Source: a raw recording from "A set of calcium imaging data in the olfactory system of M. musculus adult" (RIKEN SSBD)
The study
The authors use in vivo two-photon GCaMP imaging at several levels of the adult mouse olfactory system (sensory neurons, their axon terminals in glomeruli, mitral/tufted cells) to compare activity during nasal airflow and during odors at several dilutions.

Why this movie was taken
It is one of many recordings, not chosen for what it shows and possibly uneventful. A tracheotomized mouse receives artificial sniffing (one cycle per 0.6 s, inferred) and 'Hex' (hexanoic acid or hexanal) at 1:100, both inferred from the file label, for 12 s. Onset is not recorded; about 55 s is inferred from signal timing in sampled trials, so the end would be near 67 s. GCaMP3 reports calcium in mitral/tufted cells, probably dendrites in glomeruli (inferred). Both panels show the same 429 x 24 µm strip, 0.66 µm per movie pixel. Top: fluorescence, gray. Bottom: dF/F against the 48-53 s mean, blurred 4 µm: black no change, red +30%, yellow +80%, white +150% or more, blue -25%, cyan -50%. Frames are 0.106 s apart, each the mean of 3 scans, covering 48.0-75.8 s of an 81 s recording. No motion or bleaching correction; detector offset not subtracted.

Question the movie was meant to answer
Does mitral/tufted calcium in this strip change around the odor period, and if so where, when and in which direction?

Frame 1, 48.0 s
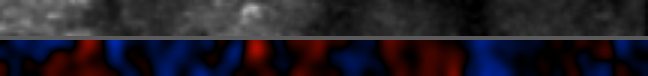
Mitral and tufted cells, the output neurons of the olfactory bulb, each send a primary dendrite into a glomerulus, where sensory axons expressing one odorant receptor release glutamate onto its tuft. GCaMP3 in these cells brightens as calcium enters through glutamate receptors and voltage-gated channels, so it reports excitation, while periglomerular and granule cell inhibition can pull calcium below its resting level. The strip probably crosses several glomeruli: patches of brighter neuropil, one holding a compact bright spot that could be a dense tuft or a soma, alternate with dim gaps. Resting brightness also depends on GCaMP expression and depth, so the bright patches are not necessarily the most active.

Because the trachea is bypassed, the pump rather than breathing sets nasal airflow. Airflow alone can drive sensory neurons, which in other work respond to mechanical pressure, so the cells may already receive rhythmic input. The experiment asks what the odor adds, and whether glomeruli are excited, suppressed or left alone.

About 7 s before the inferred onset, the cells are in their airflow-only state. Small rises and falls of calcium signal are interspersed, mostly within about 30% of baseline and without filling whole glomeruli, so photon noise, slight tissue motion or sniff-linked fluctuation could each explain them.

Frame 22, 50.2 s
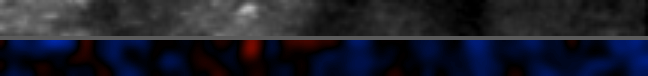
The mitral and tufted cells show no large calcium response during airflow alone; what the strip mainly records is the brain moving. By 49.5 s the compact bright spot and the neighbouring glomerular neuropil had shifted together by about 10 µm along the strip, and by 49.7 s they were almost back. The dF/F pattern largely reversed during the shift, with a rise beside a fall at the bright spot and at the dim gap between patches, as displacement would produce and separate glomerular activity would not. Only one such shift occurs in about 2 s, too few for the animal's own breathing, so a brief body movement is likelier. The tissue also sits a few micrometres from its average baseline position, which explains the persistent rise at the spot.

Beneath this, the dim far end rises and falls by up to about 10%, peaking near 48.1, 48.7, 49.4 and 50.0 s. That spacing matches the 0.6 s artificial sniff. Airflow-driven glutamate release could cause it, as could slight pulsing of the tissue with nasal pressure. A real odor response should outlast these changes and fill a glomerulus.

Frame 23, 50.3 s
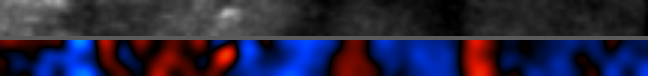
The bulb tissue has moved again, and the mitral and tufted cells still show no activity change separable from that movement. In about 0.1 s the compact bright spot and the edges of the dim gap between glomerular patches slid the same way along the strip, by roughly 13 µm. Calcium signal appears to fall where the spot's bright neuropil has moved away, and to rise at the gap's far edge, where brighter neuropil has moved in.

The fall is therefore poor evidence for inhibition by periglomerular or granule cells. It is also abrupt for calcium clearance, since GCaMP3 usually takes several tenths of a second to dim.

This shift comes about 0.8 s after the one at 49.5 s, but more than a second of stillness preceded that one and the two differ in size. Breathing would be more regular, so a brief bout of body movement fits better. The interval does not match the 0.6 s sniff either. Any sniff-linked calcium beneath it is hidden for the moment, and this is still well before the inferred odor onset.

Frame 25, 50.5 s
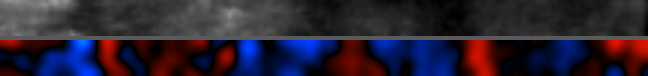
The bulb tissue stays displaced, then starts to relax, while the mitral and tufted dendrites at the far dim end of the strip gain signal. Around 50.4 s the compact bright spot slides about 3 µm further the same way. By 50.5 s it is moving back and looks fainter and less compact, so the tissue probably also moved in depth or across the strip. The rises and falls at glomerular borders weaken with this return, as expected of displacement.

The far end differs: it goes from about 10% below baseline to roughly 15% above it within 0.2 s, with parts reaching 20-30%, and keeps rising while the rest relaxes. Simple sliding along the strip does not explain that well. The peak falls about 0.6 s after the one at 50.0 s, on the rhythm this end has kept since 48.1 s, so a sniff-paced signal fits. It is larger than the earlier peaks, and the movement probably adds to it. Whether the rhythm is calcium driven by airflow or tissue pulsing with nasal pressure is not settled. Odor is not expected for several more seconds.

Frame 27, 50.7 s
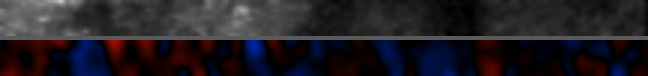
The bulb tissue is settling back toward its resting position, and the mitral and tufted cells show no calcium change that outlasts the movement. The compact bright spot travels back about 6 µm in 0.2 s, more slowly than it was displaced, and sharpens again, which supports the idea that it had also left the focal plane. As it returns, the rises and falls at the glomerular borders fade together; those left at the spot and the dim gap suggest the tissue is not quite back at its average position.

The far-end rise has also nearly gone. Falling within about 0.2 s of its peak is what each earlier cycle there did, so this is probably another turn of the sniff-paced rhythm, enlarged by the movement, rather than photon noise. Briefly the spot looks like a bright rim around a darker centre, as a soma with GCaMP3 excluded from its nucleus would, but tangled dendrites could look similar.

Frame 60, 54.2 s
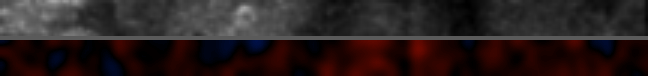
The mitral and tufted dendrites already carry a weak rhythm at the artificial sniff rate while the bulb tissue is nearly still. From 51.2 s onward every patch brightens slightly about every 0.6 s, with peaks near 51.2, 51.8, 52.4, 53.0, 53.6 and 54.1 s. The swing is only about 2-3% either side of the mean in the glomerular patches and about 8% at the extreme far end. The far patch peaks at 7-8% between 52.4 and 53.7 s, but falls almost to baseline after each cycle, so it shows repeated small pulses rather than one sustained rise.

The glomerular borders hold to within about 1 µm, so sliding does not cause it. Airflow could drive glutamate release, since sensory neurons respond to air pressure in other work (PMC8007577) and about a tenth of superficial tufted cells respond to clean air (PMC6597857). Tissue pulsing slightly in depth with nasal pressure would look similar.

The bright spot repeatedly shows a rim about 11 µm across around a darker centre. This strengthens the soma reading, perhaps a tufted cell beside its glomerulus. The fall at its edge probably reflects a baseline that includes displaced tissue, not inhibition.

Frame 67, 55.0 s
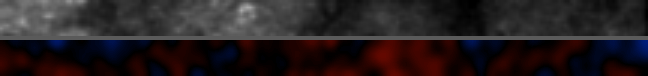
Mitral and tufted dendrites show no sustained odor response yet, and the weak sniff-paced rhythm simply continues. The modest rise noted at 54.2 s in the patch beside the far one sinks to about baseline by 54.6 s, then much of the dim half brightens together at 54.8 s, by about 5-8% averaged over each patch and more in places. By 55.0 s the far end is below baseline again, while the neighbouring patch stays raised by about 6%.

This peak comes about 0.6 s after the last, as the previous ones did, so it belongs to the same rhythm rather than to chance noise. The probable soma and glomerular borders shift by little more than 1 µm, so sliding along the strip is not the cause. Airflow-driven sensory input shared by several glomeruli could do this; a small pulsing of focus with nasal pressure remains possible.

The neighbouring patch differs slightly, because it does not dip after the 54.8 s peak as it did in earlier cycles. With the inferred onset only now arriving, that could be the first trace of odor, but it is too small to credit.

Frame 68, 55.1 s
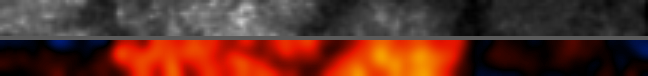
Mitral and tufted dendrites in two neighbouring glomerular patches have just been strongly excited, the first change here that looks like an odor response. Within about 0.1 s, GCaMP3 rises by roughly 30-60% in the patch holding the probable soma and by up to about 80% in its dimmer neighbour. The bright patch at the near end and the far dim patch stay near baseline.

The glomerular borders hardly move, and the rise fills both patches but stops at their outer edges, so neither sliding tissue nor a general brightness change explains it. Odor-activated sensory axons are probably releasing glutamate together on one inhalation, driving a spike burst and rapid calcium entry. The dim neighbour was already slightly raised at 55.0 s, which could have been the start of this response rather than airflow fluctuation.

The timing suits the inferred odor onset, but that onset was itself estimated from such signals. Persistence over further sniffs would strengthen the odor reading.

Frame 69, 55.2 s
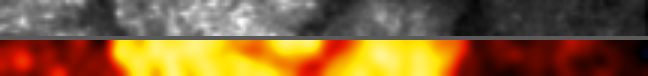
Excitation of the mitral and tufted dendrites is still building in the same two neighbouring glomerular patches. Within another 0.1 s GCaMP3 climbs to roughly 80-110% above baseline across most of both, while their outer borders stay sharp and in place. The continued climb could be ongoing glutamate input and spiking, or GCaMP3 still catching up with calcium that entered a moment earlier.

The dim seam between the patches rises less, which supports two separate glomeruli, probably driven by the same inhalation. The probable soma also rises less than the surrounding neuropil, perhaps because somatic calcium climbs more slowly or because its resting signal is high.

The near-end patch, close to baseline at 55.1 s, now gains about 15-35%. Its strongest point lies away from the active pair, so scattered light explains it poorly; weaker or later input could. The far patch rises only 10-20%, within its earlier fluctuations. No inhibition is evident.

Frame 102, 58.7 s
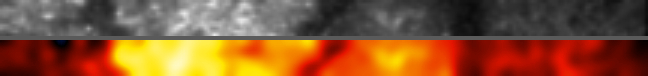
The odor response now follows the sniff in one glomerular patch and at first hardly at all in its neighbour. In the patch holding the probable soma, mitral and tufted calcium pulses every 0.6 s, from about 60-120% above baseline in the troughs to 100-150% or more at the peaks. Each inhalation therefore renews glutamate release, and much calcium clears in between. The dimmer neighbour rises past 150% and shows little rhythm until about 56.8 s, then falls to peaks near 75% and troughs near 50% by 58.7 s, pulsing clearly as it does. Borders stay put, so motion is not the cause.

The odor should still be flowing, so receptor adaptation, reduced glutamate release or growing periglomerular inhibition could each contribute to the unequal decay. In other work, higher odor concentration brings more adaptation and weaker inhalation coupling of glutamate input (PMC8059884), which would suit a neighbour with very sensitive receptors.

The near-end patch peaks near 54%, pulsing with the sniff. The far patch rises more slowly to about 43%, with little rhythm, so it is probably weakly excited rather than brightened by light spreading from the active pair. Both have roughly halved by 58.7 s.

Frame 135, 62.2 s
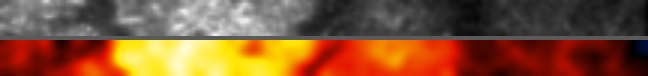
Each artificial sniff now drives its own calcium pulse in both strongly excited glomeruli, about 7 s into the inferred odor period. In the patch holding the probable soma, mitral and tufted calcium on its stronger side swings between about 90-110% and 140-150% above baseline every 0.6 s, and the side toward the dim neighbour between about 55-70% and 95-115%. The dimmer neighbour swings in time with it, its peaks slipping from about 74% to 61% and its troughs from about 50% to 37%, so its adaptation has largely slowed.

The apparent plateau is thus a train of responses: glutamate released on each inhalation replaces calcium that has partly cleared since the last one, perhaps helped by recurrent excitation among dendrites sharing the tuft. The brief high values in the strong patch are sniff peaks.

The near-end patch also pulses, at about 10-35%. The far patch holds about 20% until 60.5 s, drops to roughly 10% at 61.1 s and partly recovers, without a clear sniff rhythm, so its input may be weaker or slower. The slight fall at its extreme edge is too dim and local to show inhibition. Borders remain still.

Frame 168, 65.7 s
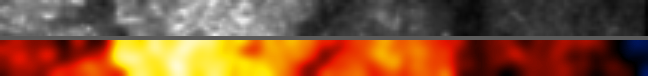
The mitral and tufted dendrites keep responding to every sniff, with no sign yet of the odor ending. About 10 s into the inferred stimulus, the stronger side of the probable soma's patch still pulses each 0.6 s, between roughly 70-95% and 125-140% above baseline. The dimmer neighbour pulses between about 30% and 60%. Sensory axons are therefore still releasing glutamate on each inhalation.

Adaptation continues slowly and unevenly. The side of the strong patch toward the dim neighbour is weaker throughout and declines faster, its peaks falling from about 100% to 75%. The two sides rise and fall together, so the low values at 62.8 and 65.1 s are sniff troughs rather than moments when the sides part. This roughly 130 µm patch may contain two glomeruli sharing one inhalation rhythm, or a single tuft with graded input or inhibition; nothing here decides between them.

The probable soma still rises less than its neuropil, which weakens my earlier idea of slow somatic calcium; a high resting signal or displaced baseline fits better. The small fall at the far edge recurs but remains too dim to establish inhibition.

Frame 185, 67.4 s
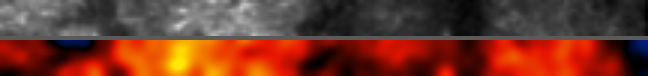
The odor-driven excitation is breaking down at about the inferred odor end, as the sniff-by-sniff pulses fail. In the strong glomerular patch the last full pulse peaks at 66.7 s, near 120% above baseline on its stronger side. Mitral and tufted calcium then falls to about 60% by 67.1 s, no faster than after earlier sniffs. What changes is the next sniff, which lifts it only to about 73% before it falls again, to about 55% by 67.4 s. Loss of glutamate release explains this without a loss of focus. The tissue does shift by about 1 µm at 67.0 s, enough to alter fine detail such as the raised structure in the near-end patch, already present, and the below-baseline spot beside it.

The dim neighbour pulses with peaks at 65.5, 66.2 and 66.8 s, up to about 60%. It then misses the next sniff altogether and sinks to about 16% by 67.4 s.

The far patch does the opposite, rising from about 10% at 67.0 s to 31% on average at 67.4 s. Release from inhibition is possible, as is a sensitivity that favours falling odor concentration; its cause is not visible here.

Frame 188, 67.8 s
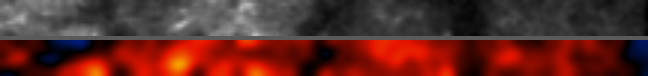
The mitral and tufted dendrites in the strong glomerular patch keep losing calcium, as expected once odor-driven glutamate release stops. GCaMP3 on the stronger side slips steadily from about 54% to 28% above baseline, with a narrow spot still near 60%, while the fine neuropil texture largely stays in place. No sniff pulse interrupts the fall, so this looks like calcium clearance and GCaMP3 decay after the weak last pulse at 67.2 s. The near-end structure and its below-baseline neighbour persist, a mark of the small tissue shift at 67.0 s.

The far patch also fades, from about 31% to 16% on average, most clearly after 67.6 s. Its rise was therefore brief, lasting about half a second. That weakens sustained release from inhibition and, since the tissue moves little, a focus shift as its sole cause.

The dim neighbour reaches its low of about 13% at 67.6 s, then turns upward to about 24% at 67.8 s as the far patch falls. Another sniff carrying airflow or residual odor could cause this, but one rise is not a rhythm.

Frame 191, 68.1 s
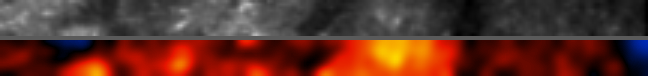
The mitral and tufted dendrites of the dim neighbouring glomerulus are excited again, abruptly and almost alone. Within about 0.1 s of 67.8 s, GCaMP3 there jumps from about 24% to 54% above baseline on average, peaks near 60% at 68.0 s, higher at its core, and begins to fall by 68.1 s. The rise fills the patch and stops at its oblique edge along the dim seam, while neuropil texture stays put, so motion is an unlikely cause. The strong patch keeps fading slowly, and the far patch sinks to about 10%.

A synchronous glutamate burst from this glomerulus's sensory axons on one inhalation would fit, driven by residual odor or airflow. Rebound, as inhibition linked to the strong glomerulus wanes, is also possible. The peak comes 1.2 s, or two sniffs, after that at 66.8 s, so it keeps the sniff phase of the odor period with one response missed between. That gap suggests input to this glomerulus briefly failed and then returned, rather than simply fading as odor thinned. The earlier drop therefore did not mark the end of its excitation.

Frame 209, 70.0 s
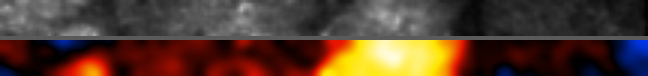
The mitral and tufted dendrites of the dim neighbouring glomerulus enter a second, sustained excitation, while the rest of the strip quiets. Their calcium climbs in steps, one per sniff: peaks of about 60% at 68.0 s, 106% at 68.6 s, 130% at 69.1 s and 133% at 69.8 s, where the core is near 150%, with troughs rising from 30% to 76%. The patch's sharp edges and inner texture stay in place, so this is calcium rather than motion. The single burst I suggested at 68.1 s is therefore not enough; input renewed on each sniff, summed by slow GCaMP3, fits better.

The strong patch meanwhile drops to pulses of roughly 10-25% and the far patch to near baseline, as if odor drive has mostly ended for them. This opposite course suggests an off-response, which juxtaglomerular neurons show in other work (PMC3578271). Release from inhibition, or sensory axons recovering from adaptation or depolarization block as residual odor thins, are possible causes. Because every sniff drives a pulse, continued sensory input is more likely than inhibitory rebound alone. Three other recordings of this strip show the same divergence, so it is not a chance event.

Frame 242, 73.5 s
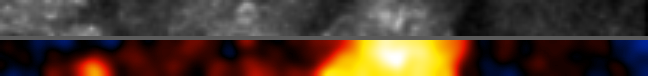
The dim neighbouring glomerulus now answers every sniff with a large calcium pulse, about 6 s after the inferred odor end. Averaged over the patch, its mitral and tufted dendrites swing between about 65-78% and 113-132% above baseline every 0.6 s, the core passing 150% on several peaks. The peaks and troughs decline only slowly, from 132% and 78% near 70.3 s to 113% and 63% by 73.4 s. A brief rebound from inhibition could not sustain this. Continuing glutamate release from axons sensitive to thinning residual odor, or from airflow, perhaps amplified by dendrites exciting one another, fits better. Airflow alone is a weak candidate, since before odor it produced swings of only a few percent here.

The strong patch pulses faintly on the same sniffs, from peaks near 20% to about 11%, with troughs of 10% or less. Its pulses are larger on the side away from the dim neighbour, so they are not just that neighbour's light spreading; they probably reflect traces of odor. The far patch stays near baseline. Stable borders and the unchanged near-end pair argue against new motion, although the small earlier tissue shift leaves fine local values uncertain.

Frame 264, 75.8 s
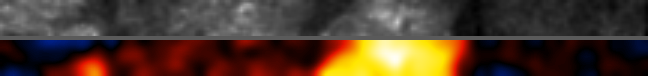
The dim neighbouring glomerulus keeps its mitral and tufted dendrites responding to each sniff to the movie's end, almost 9 s after the inferred odor end. Averaged over the patch, GCaMP3 peaks at about 99% above baseline at 74.0 s, 111% at 74.5 s and 109% at 75.2 s and is rising again at 75.8 s, with troughs of about 55-60% between. Every 0.6 s cycle carries a pulse. The strong patch follows faintly, between about 2 and 12%, while the raised near-end spot and glomerular borders hold steady, so motion or a brightness change across the strip is unlikely. Rhythmic airflow carrying residual odor probably sustains the glutamate release; other work with artificial inhalation also attributes small responses after odor to incomplete clearance from the nose (PMC6597857).

Across the movie, odor seems to excite two glomeruli strongly and others weakly. One recovers; the other is re-excited around odor offset. No convincing inhibition appears. An off-response and lingering odor cannot be told apart without a measure of odor at the nose.

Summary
Mitral and tufted cells extend dendrites into glomeruli, where sensory axons release glutamate; GCaMP3 reports the resulting calcium entry. From 48.0 to 55.0 s, with airflow alone, these dendrites showed no sustained response. Two brief tissue shifts of 10-16 µm explained the larger early changes, and beneath them lay a weak rhythm of a few percent at the 0.6 s sniff rate.

At 55.1 s, two neighbouring glomerular patches were excited almost together, and calcium reached at least 150% above baseline across much of both by 55.8 s. The near-end and far patches gained about 40-55%. The strong patch pulsed with every sniff from the start; its dim neighbour showed little rhythm for about 1.5 s, then adapted to less than half its peak by 58.7 s and pulsed clearly. Both kept responding to each inhalation until 66.8 s.

The strong patch lost its pulses after 66.7 s and fell to 10-25% by 70.0 s. The dim neighbour missed one sniff, then rose again from 67.8 s, reached about 130% on average by 69.1 s and pulsed with every sniff, declining slowly, to 75.8 s.

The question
Yes, for this strip. Mitral/tufted calcium rises near the expected odor onset: strongly in two adjacent glomerular patches, weakly in the near-end and far patches (55.1-58.7 s). The strong patch declines near the expected offset (66.7-70.0 s), while its dim neighbour rises again and stays high (67.8-75.8 s). The far patch has a brief rise near 67.4 s. The borders move little during these large increases, so they are not motion. No convincing inhibition appears; the small falls lie at displaced structures or in very dim tissue.

Three other recordings of the same strip with the same odor label show the same onset, adaptation, missed sniff and second excitation, so the sequence is reproducible. Attribution to odor is weaker: onset was inferred from similar signals, offset follows from it, and no blank was available. A tissue shift of about 1 µm near 67 s affects fine detail, not the glomerular course.

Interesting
1. The dim neighbour's second excitation, while the strong patch recovers, could be an off-response, recovery of its sensory axons from depolarization block or adaptation, or sensitivity to residual odor. Its pulses on every sniff favour continued sensory input over inhibitory rebound alone. I am confident of the divergence, not its cause. Several dilutions, odor concentration measured at the nose and simultaneous imaging of sensory axon terminals would help separate these.

2. Sniffs pace the input: both strong patches pulse every 0.6 s, and I am confident of this. The dim neighbour is nearly unmodulated just after onset yet strongly modulated after offset, which would suit receptors saturated by high odor and relieved as it thins; in other work, inhalation coupling weakens as concentration rises (PMC8059884). The weak rhythm before odor could be airflow-driven calcium or tissue pulsing with nasal pressure. Changing the sniff rate, blocking the nostril and imaging a calcium-insensitive marker would test these.

3. The strong patch's two sides pulse together but adapt differently, the side toward the dim neighbour falling faster. It may contain two glomeruli or unevenly driven dendrites. My confidence in the structure is low. A depth stack with labelled sensory axons could locate glomerular borders, and blocking GABA receptors could test for local inhibition.

